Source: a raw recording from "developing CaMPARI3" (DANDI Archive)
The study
The authors develop CaMPARI3, a new version of a fluorescent calcium sensor that violet light converts permanently from green to red while calcium is high. They express CaMPARI1 and candidate variants in mice with viral vectors and compare them by two-photon imaging of the living visual cortex.

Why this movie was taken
It is one of many recordings made for that comparison. Here a living mouse (AAV CaMPARI 1 C5, P60) carries the older CaMPARI1 from a local AAV injection; primary visual cortex, 160 µm deep by the recording's name, 950 nm excitation. The sensor also dims reversibly when it binds calcium, so active neurons get darker. Left: fluorescence, fixed contrast. Right: same area, the fall below each pixel's 85th percentile in this clip, in noise units, 1 (black) to 10 (white), so dimming looks white. 150 frames over 29.8 s, each averaging 6 raw frames, smoothed in time (0.30 s) and space; raw frames 895-1794 of 9640, central 320x492 px. The excerpt was placed to include the clearest local dip in the authors' traces, so it is not random. Flickering mottle is noise; tissue movement, bleaching, stray light or vessel shadows can also show, and none was corrected. Whether or when stimuli or violet light were given is not stated. Scale not recorded; view may be rotated or mirrored.

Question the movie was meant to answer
Does CaMPARI1 fluorescence change over time in this field, and if so where, when, and does it look like local activity or a field-wide change?

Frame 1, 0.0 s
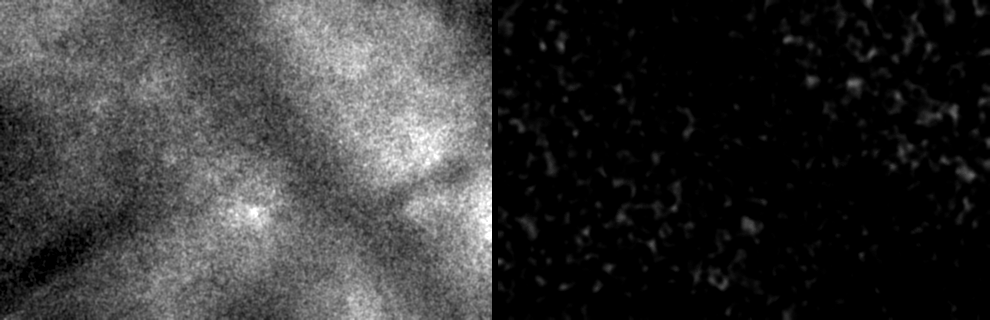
Neurons of mouse primary visual cortex, probably in layer 2/3 given the 160 µm depth, are making CaMPARI1 from a locally injected AAV. The sensor joins a photoconvertible fluorescent protein to calmodulin and a calmodulin-binding peptide. When a neuron fires, calcium enters through voltage-gated channels and binds calmodulin, and the resulting shape change dims the fluorophore. The dimming reverses as pumps and exchangers clear the calcium, whereas permanent conversion also needs violet light. The recording therefore tests whether cells or patches of neuropil darken on their own, as local activity should make them, or whether the whole field dims together.

At this moment the tissue sits near its resting, low-calcium level. The labelled neuropil gives a diffuse glow with few resolvable cell bodies; one compact bright spot may be a soma or a strongly labelled process. Branching dark bands cross it, probably blood vessels or the shadows of vessels nearer the surface, since blood carries no sensor and absorbs light. The dimming map is almost empty, with only faint, scattered specks, slightly denser at the edge of the brightest neuropil. These are too weak and irregular to separate from noise, so no neuron can yet be called active.

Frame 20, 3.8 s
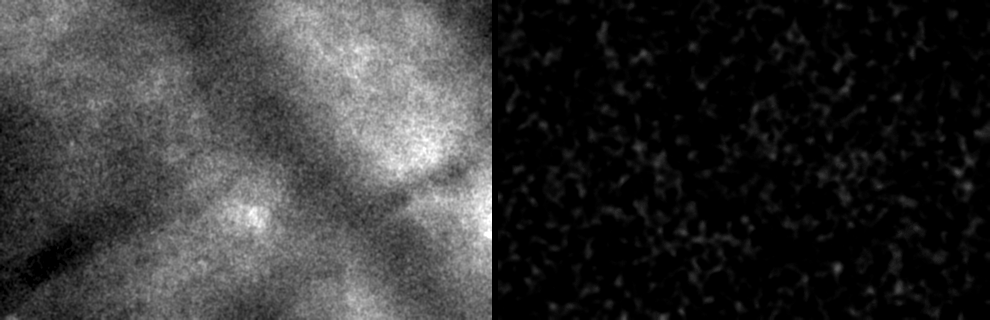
The labelled neurons and neuropil stayed near their resting calcium level through most of these 3.8 s, apart from one shallow dip along the broad dark band. Fluorescence in the band fell by about 4-6% to a low at 1.6 s and recovered by about 3 s, while the brightest neuropil and the tissue across the band changed by only about 1%. That is too weak to form a stripe in the dimming map, whose faint specks mostly change place. A dip confined to the band fits a vessel or its shadow better than neurons firing.

The compact bright spot also dimmed slightly relative to its surroundings, by about 4% at 1.4-2.4 s, and recovered by about 3.4 s. If it is a soma this could be a small calcium rise, but the change is at the edge of the noise.

The quiet elsewhere does not prove that the cells were silent. Layer 2/3 neurons in mouse visual cortex are known to fire sparsely, and one or a few spikes probably bind too little CaMPARI1 to dim it above this noise, especially in neuropil, where many processes are averaged together.

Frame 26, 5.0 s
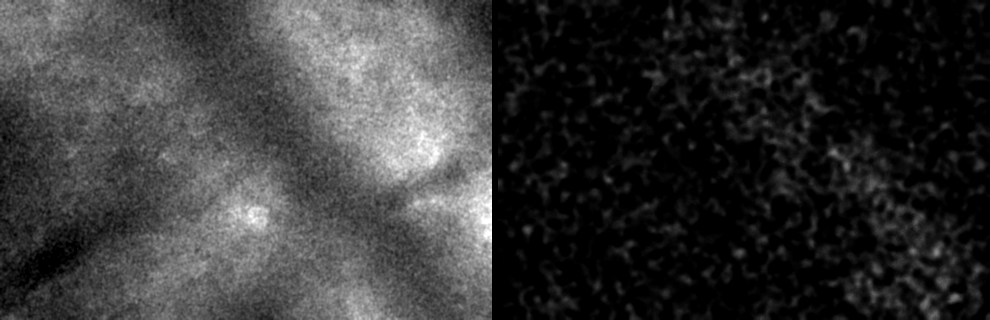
A weak dimming emerged over the broad dark band and its border with the brightest neuropil, and it looks more like a deepening vessel shadow than neurons firing. The dimming map begins to cluster there at about 4.2 s, then fills in over the next 0.8 s into a mottled stripe that continues past the side branch. Unlike the earlier flicker, this pattern holds its place. The band loses about 8% of its fluorescence by 5.0 s, against about 2% in the tissue across it and 1% in the brightest neuropil.

Calcium entry should dim somata or patches of neuropil, with no reason to follow a vessel-like band and be strong in its dim interior. Both borders of the band move outward as it darkens, as expected if a vessel above the focal plane dilates and absorbs more light. Sideways movement is too small, well under a tenth of a cell's width, to darken the middle of so broad a band. Weak neuropil activity cannot be excluded. The compact spot shows no clear dimming, and the field as a whole does not dim evenly.

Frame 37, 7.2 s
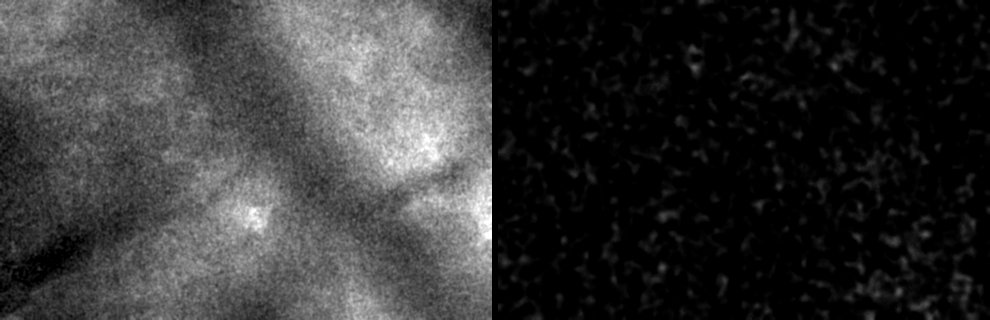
The dimming along the vessel-like band reversed, so whatever darkened it lasted about 3 s and left no lasting loss of fluorescence. The stripe held its place, was strongest at about 5.8-6.2 s, with a small denser patch near the side branch, then weakened by 6.8 s. At 7.2 s only faint traces remain at its lower end. Recovery argues against bleaching.

Timing alone does not settle the cause, because calcium clearance and release from CaMPARI1 could also take seconds. But the whole width of the band rose and fell together along its length, which fits a changing vessel shadow better than independently firing neurons. Breathing and heartbeat are normally too fast for one 3-s episode; a brief change in vessel diameter is more plausible, perhaps with a postural shift behind it. The denser patch could hide some local neuropil activity, but it never separates from the stripe. The compact spot still shows no clear dimming.

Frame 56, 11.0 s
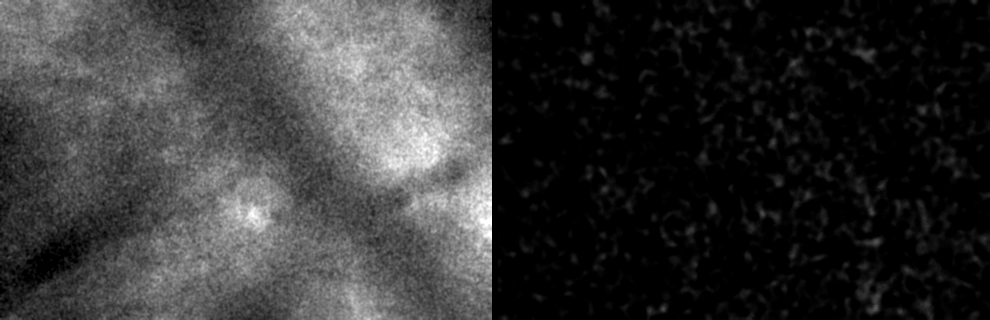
A second, weaker dimming passed along the broad dark band and into the neuropil below the side branch, while a separate small patch dimmed in the brightest neuropil. The regional change becomes detectable at about 8.4 s, peaks near 9.0-9.2 s and has mostly gone by 9.8 s. The band falls by about 5-7%, while the tissue across it stays almost clean, so it is neither confined to a cell nor field-wide. By 10.2 s the tissue has brightened again and the map is emptier than in the opening seconds. Swings of both signs along the band suggest a vessel shadow that deepens and lifts.

The patch in the upper bright neuropil behaves differently. It rises from about 7.6 s, is strongest at 9.4 s and is still present at 11.0 s, after the regional dimming has reversed. It lost about 6% relative to its surroundings, more than patches of that size do by chance. Calcium rising in one soma or cluster of processes could do this. No clear cell outline lies there, so displacement of a fine bright structure remains possible. The compact spot shows no clear dimming.

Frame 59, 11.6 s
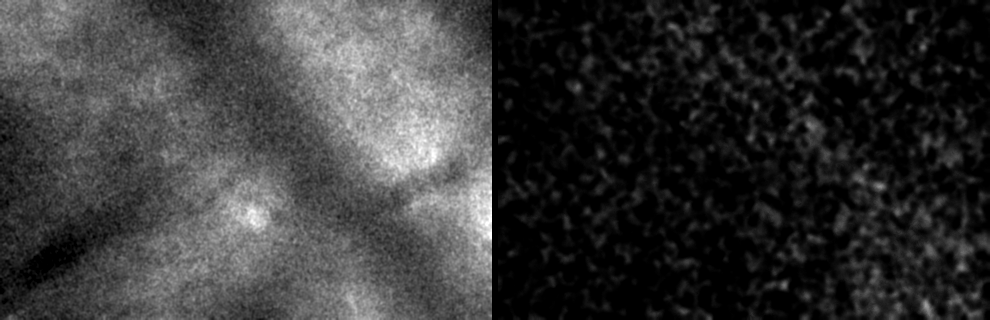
A third and broader dimming is starting along the broad dark band, and it still looks more like a deepening vessel shadow than neurons firing. It becomes detectable at about 11.2 s and is still building at 11.6 s. It combines the two earlier patterns, with dense signal in the tissue below the side branch and a mottled stripe running up the band and its bright-side border. Faint flecks also increase across the opposite side, so a weak field-wide component is present, but the strong regional gradient remains.

Broad synchronous synaptic input could load calcium into many processes at once, yet calcium alone does not explain why the vessel-like band dims most each time. Small denser patches beside the side branch hold their place as they brighten in the map, but rise with the surrounding dimming, so none can be called an active cell. The small patch in the upper bright neuropil is still faintly dim. The compact spot shows no clear dimming.

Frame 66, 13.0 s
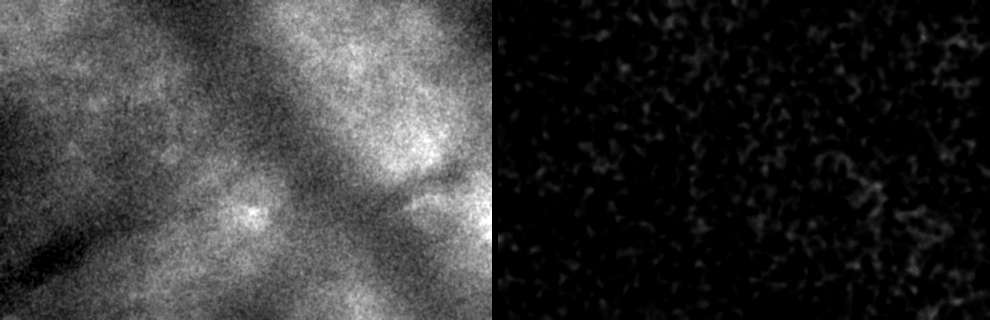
The third dimming peaked and reversed without revealing an active neuron, and its layout again favours a vessel shadow. The diffuse signal along the broad dark band and in the neuropil below the side branch was strongest at about 11.8-12.0 s, when the band had lost about 8-9% against 2-3% on either side, then declined until little remained in the map at 13.0 s. A dense cluster at the lower edge of this region outlasted the peak slightly, to about 12.4-12.6 s, then faded too. Recovery in about a second again argues against bleaching. Purified CaMPARI1 releases half its calcium in about 2.4 s (PMC6202339), but release may be faster in warm tissue, so speed alone does not exclude calcium.

From 12.4 s a thin, branched line stands out where the side branch meets the broad band, with a hooked line beside it. A dendrite filling with calcium could look like this, but the lines run close to borders of bright neuropil, as a slightly displaced edge would. The patch in the upper bright neuropil fades by about 12.6 s. The compact spot shows no clear dimming. Weak synchronous neuropil activity cannot be excluded.

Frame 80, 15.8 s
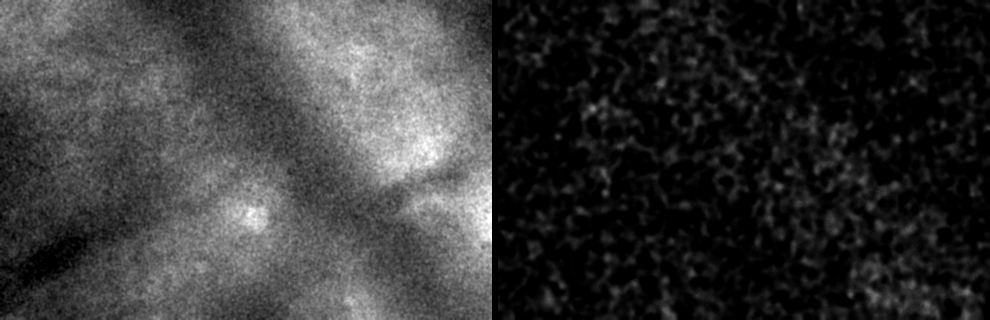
The tissue first brightened, then began a fourth dimming, a swing that fits a vessel shadow lifting and returning better than neurons firing. By 14.0-14.4 s the map is emptier than in the quiet opening, and the broad dark band is about 4-6% brighter than it was then. Calcium entry only dims CaMPARI1; brightening would require calcium to fall, which a lull in network activity could cause, but that should not favour a band where labelled neuropil is probably sparse. A narrowing vessel would let more light through. In this bright phase several small ring-shaped or rounded cells can be made out across the band when frames are averaged.

Dimming returns weakly at 14.8 s and is widespread by 15.4-15.8 s. It is denser below the side branch and along the broad band, while much of the brightest upper neuropil stays cleaner. Across the band, a small spot over one rounded cell begins to stand out from about 15.4 s, and a fainter one over a ring-shaped cell by 15.8 s. Both are still barely above the noise. The compact spot shows no clear dimming. A weak synchronous neuropil signal remains possible.

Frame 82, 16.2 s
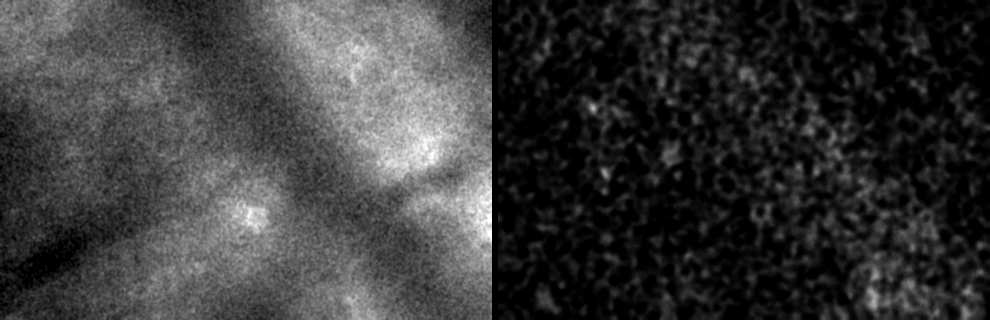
The fourth dimming keeps deepening, and two labelled cells across the broad dark band now dim more than the tissue around them, the first good candidates for local calcium signals. The main component is still regional: from 15.8 to 16.2 s the map brightens steadily along the band and below the side branch, most densely around the band's lower end. Since that area includes the sparsely labelled band, a vessel shadow still explains it better than firing.

On the opposite side, a compact patch roughly as wide as the bright spot emerges by 16.0 s and strengthens by 16.2 s without moving. It lies over a small ring-shaped cell, probably a soma whose nucleus holds less sensor. A second, sharper point sits over a rounded cell farther from the band, and a third small point nearby matches no clear cell. Calcium entering the two cells could dim CaMPARI1 like this, although they dim together with the wider change. The compact bright spot itself shows at most a faint change.

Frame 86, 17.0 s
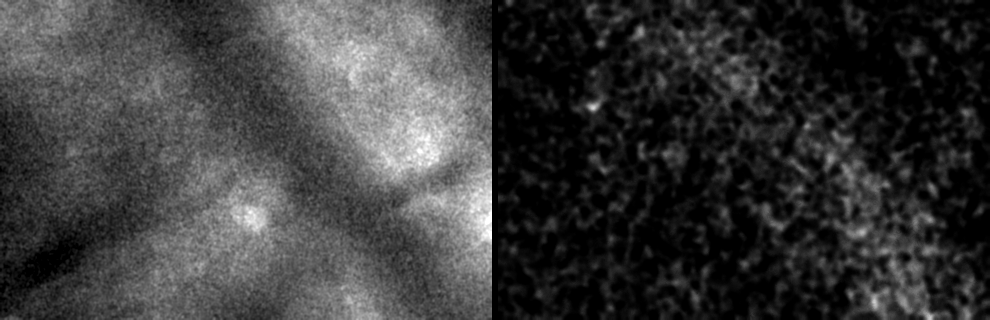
The fourth dimming is gathering along the broad vessel-like band, while the two cells across it stay dim. Between 16.2 and 17.0 s the diffuse signal sharpens into a nearly continuous stripe along the band and its bright-side border, densest toward the lower end, while the adjacent bright upper neuropil stays clean. The band has lost about 11-12% of its brightness, against 4% across it and 2-3% in the brightest neuropil. Since labelled neuropil is probably sparse in the band, calcium entry is a poor explanation for this shape; a widening vessel that absorbs more light fits better.

The patch over the ring-shaped cell is strongest at about 16.4 s and looks more diffuse by 17.0 s, but the cell remains about 7% dimmer than its surroundings would predict. The point over the rounded cell keeps strengthening. Persisting while the regional stripe gathers elsewhere favours a local source, since a shadow centred on the band should not single out these two cells. The third, unmatched point peaks at 16.2 s and fades. The compact spot shows no clear dimming.

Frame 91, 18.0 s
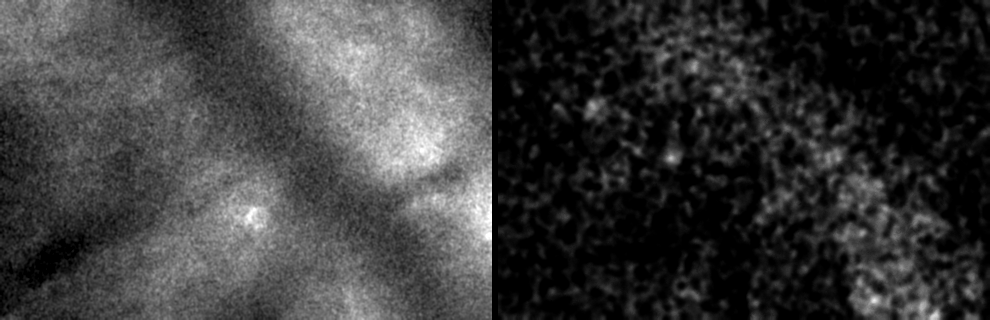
The fourth dimming is holding along the vessel-like band rather than reversing, and the two labelled cells across it are now at their clearest, so local calcium entry is a serious possibility. The stripe broadens slightly toward the bright side at its lower end, but the adjacent upper neuropil stays clean. A lasting increase in vessel diameter fits this better than firing, although slow, synchronous neuropil activity is not excluded.

The patch over the ring-shaped cell tightens again from about 17.4 s and is distinct by 17.8 s, at the same site as at 16.2 s. The one over the rounded cell, strongest near 17.4 s, stays in place and becomes blurrier by 18.0 s. Each cell is about 9% dimmer relative to its surroundings than it was in the bright phase, and most nearby labelled cells change much less, including one lying closer to the band. A vessel shadow should not skip that cell. A shift in focus could hide single cells, but the fine texture of the tissue stays much the same. The compact spot shows no clear dimming.

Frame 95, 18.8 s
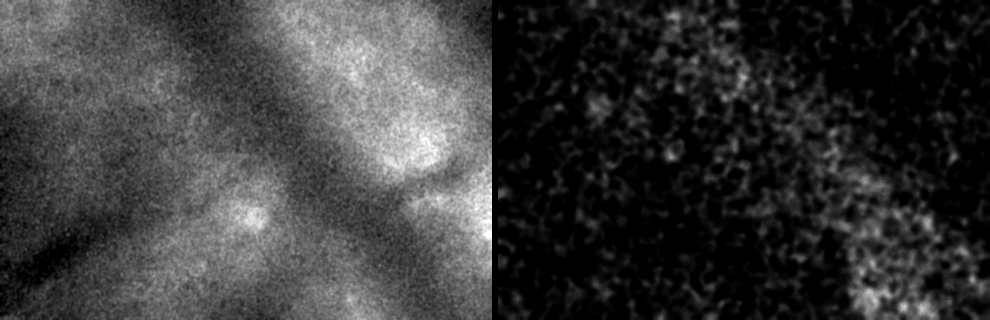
The two dimmed cells across the broad dark band ease slightly while the regional dimming persists, so their signals do not simply follow the band. Both patches in the map weaken by about a quarter between 18.0 and 18.8 s but stay well above their surroundings, and each cell remains about 8-9% dimmer than the tissue around it would predict. After more than 2 s of dimming, this slow easing could reflect calcium being cleared and leaving CaMPARI1; purified CaMPARI1 lets go of half its calcium in about 2.4 s (PMC6202339).

As it fades, the patch over the ring-shaped cell becomes lopsided, with a faint arc around a darker centre. That could be cytoplasm around a nucleus holding less sensor, since the cell itself has a ring-shaped outline, although similar small rings occur throughout the noise. Meanwhile the stripe stays densest at the band's lower end and the upper neuropil stays clean, still favouring a lasting vessel shadow. The compact spot shows no clear dimming.

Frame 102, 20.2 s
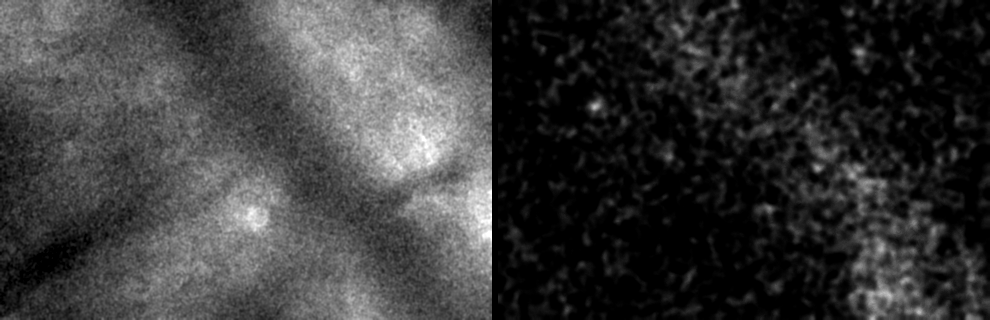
One of the two dimmed cells across the band deepened again in the same place, and a third site began to dim in the brightest neuropil. The patch over the rounded cell, the one farther from the broad dark band, eased until about 19.4 s without vanishing, then tightened into a compact point at 19.8 s and was clearest at 20.2 s, while the surrounding tissue became quieter. Renewed calcium entry into one soma could do this, and here a matching cell is present. The ring-shaped cell nearer the band eased more, to a minimum in the map near 19.6 s, and recovered only weakly by 20.2 s. The two cells therefore share a broad time course but not its details, which is easier to explain by separate calcium signals than by one shadow.

From 19.6 s a small spot also grows in the upper bright neuropil, at the site that dimmed at about 7.6-12 s.

The regional dimming persists but eases slightly along the upper band, and stays densest at the lower end, as a lasting vessel shadow might.

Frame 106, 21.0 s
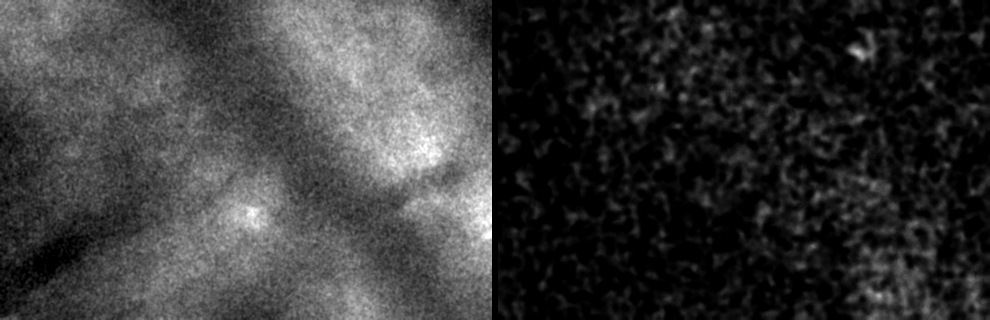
A local dimming is returning in the brightest neuropil while the regional dimming subsides, the opposite timing expected if it belonged to that wider change. It lies at the site that dimmed at about 7.6-12 s. Already visible at 20.2 s, it holds its place, stands out by 20.6 s and is strongest at 21.0 s, when the site is about 7% dimmer relative to its nearly clean surroundings. Its lopsided shape, with a faint arc beside the densest part, could be cytoplasm around a nucleus with less sensor, or an active process. No clear cell outline matches it, so a displaced fine structure remains possible, but recurrence at one place favours a fixed local source.

The patch over the rounded cell across the broad dark band weakens and blurs from 20.4 s without disappearing, and the ring-shaped cell stays weakly dim. Three sites thus follow different time courses.

The regional dimming eases most at the band's lower end, without bleaching-like permanence. Its patchy retreat, while this spot grows, separates the two processes.

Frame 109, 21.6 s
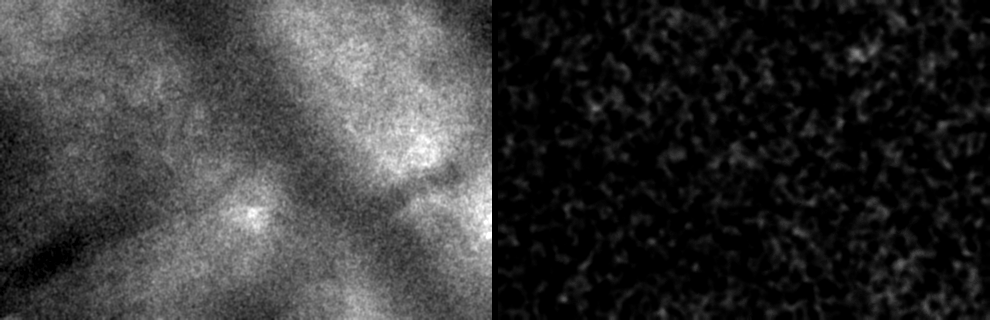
The fourth dimming is largely ending, and the local signal in the brightest neuropil weakens with it. The diffuse signal at the lower end of the broad dark band falls steadily to scattered specks by 21.6 s, although the band is still about 5% below its brightest level. This episode therefore lasted roughly 6-7 s, far longer than the others, yet fluorescence mostly recovered, so bleaching cannot explain it. A vessel shadow relaxing back remains more plausible than many neurons clearing calcium together, though the latter is not excluded.

The local spot holds its place, is still distinct at 21.2 s and weakens by 21.6 s. Calcium being cleared from one soma or group of processes could produce this fixed, gradual decline. It began to rise about 5 s after the regional dimming did, so a shared fall alone does not make them one event. The two cells across the band remain weakly dim. The compact bright spot shows no clear dimming.

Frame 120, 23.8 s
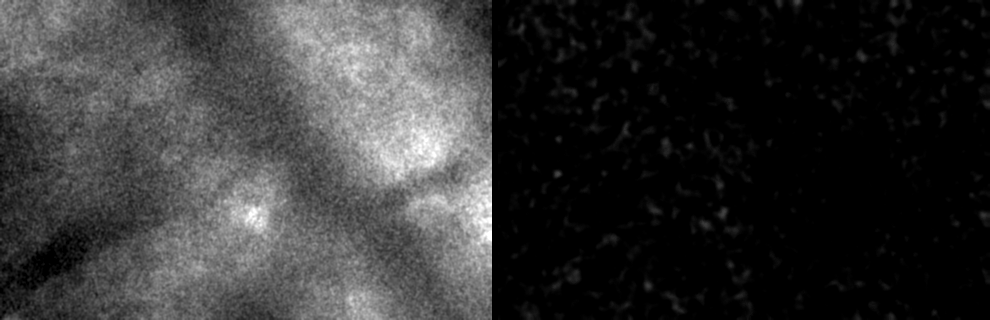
The tissue brightened again after the fourth dimming ended, repeating the upswing of 14.0-14.4 s and favouring a vessel shadow that lifts over neurons firing. Until about 23.2 s the map holds only thin speckle and the broad dark band stays about 5% below its brightest level. The map then empties within about 0.8 s, most completely along the lower band, its bright flank and the side branch, while faint specks remain on the opposite side. A drop in network calcium could brighten CaMPARI1, but should do little in the band, where labelled neuropil is probably sparse. A narrowing vessel that blocks less light would act there most.

The local site in the brightest neuropil sinks toward the speckle by 22.4 s, tightens weakly in place at 22.8-23.4 s, and is almost gone by 23.8 s. The rounded cell across the band stays slightly dim for just as long. These slow tails fit calcium leaving CaMPARI1 gradually. However, both end as the whole field brightens, and a hooked line appears briefly below the side branch, so small displacements remain a rival.

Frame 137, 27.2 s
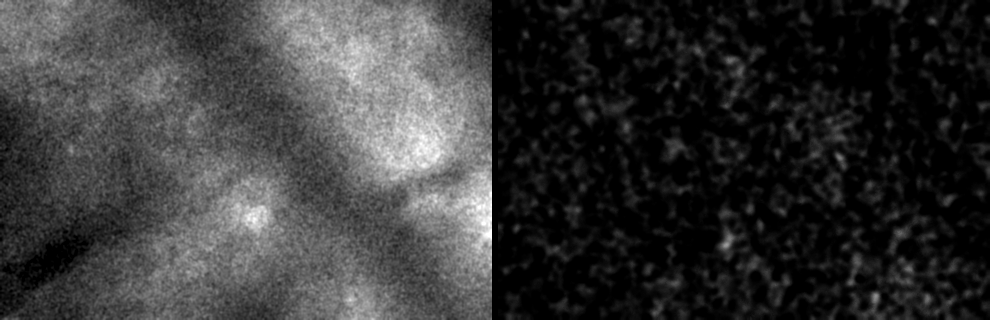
A fifth dimming is starting, led again by the broad dark band, so it looks like a returning vessel shadow with a weaker field-wide part rather than local neuronal firing. The tissue first stayed bright, with the map emptiest at about 24.4 s. Faint speckle returned by 25.6 s, changed little to 26.0 s, then thickened quickly by 27.2 s. The speckle looks evenly spread, but the band has by then lost about 6%, against 3% across it and 1% in the uppermost bright neuropil.

Synchronous network activity could dim many processes together, but the sparsely labelled band should then change least, not most. Spontaneous changes in vessel diameter near one per 10 s are known (PMC11023696). The bright peaks here come at irregular intervals, about 4 s before the one at 14.0 s and about 10 s after it, so no rhythm can be claimed.

The ring-shaped cell across the band begins to dim again by 27.2 s. A small dense patch also appears below the compact spot from about 27.0 s, where no cell outline is visible. Both rise with the wider dimming.

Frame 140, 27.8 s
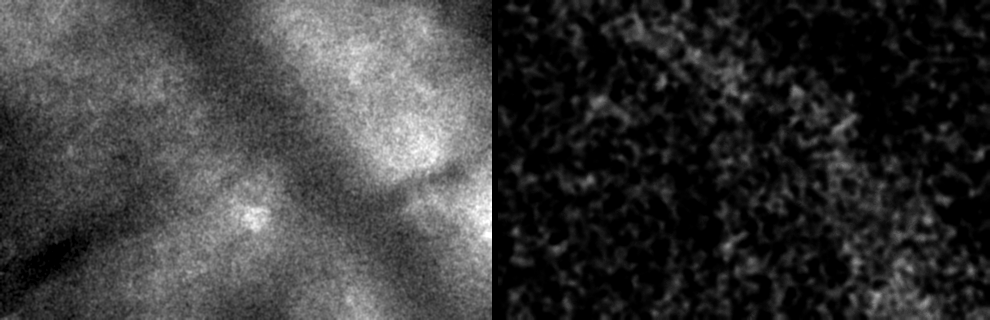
The fifth dimming is gathering along the broad dark band, repeating the pattern of the fourth and again favouring a widening vessel shadow over neurons firing. Between 27.2 and 27.8 s, diffuse signal strengthens steadily into a mottled stripe that follows the band and part of its bright-side border, densest at the lower end. The brightest neuropil stays clean and most of the opposite side changes little. Synchronous neuropil activity is not excluded.

The small patch below the compact spot peaks at 27.2 s and fades while the stripe grows. That opposite timing could reflect brief local calcium entry, but one short episode with no matching cell is poor evidence. Across the band, the rounded cell that dimmed during the fourth episode starts to dim again and strengthens in place, while the ring-shaped cell shows only a brief, weak dip. A short streak at the band's border also strengthens, but inside the wider dimming, so it cannot be called an active process.

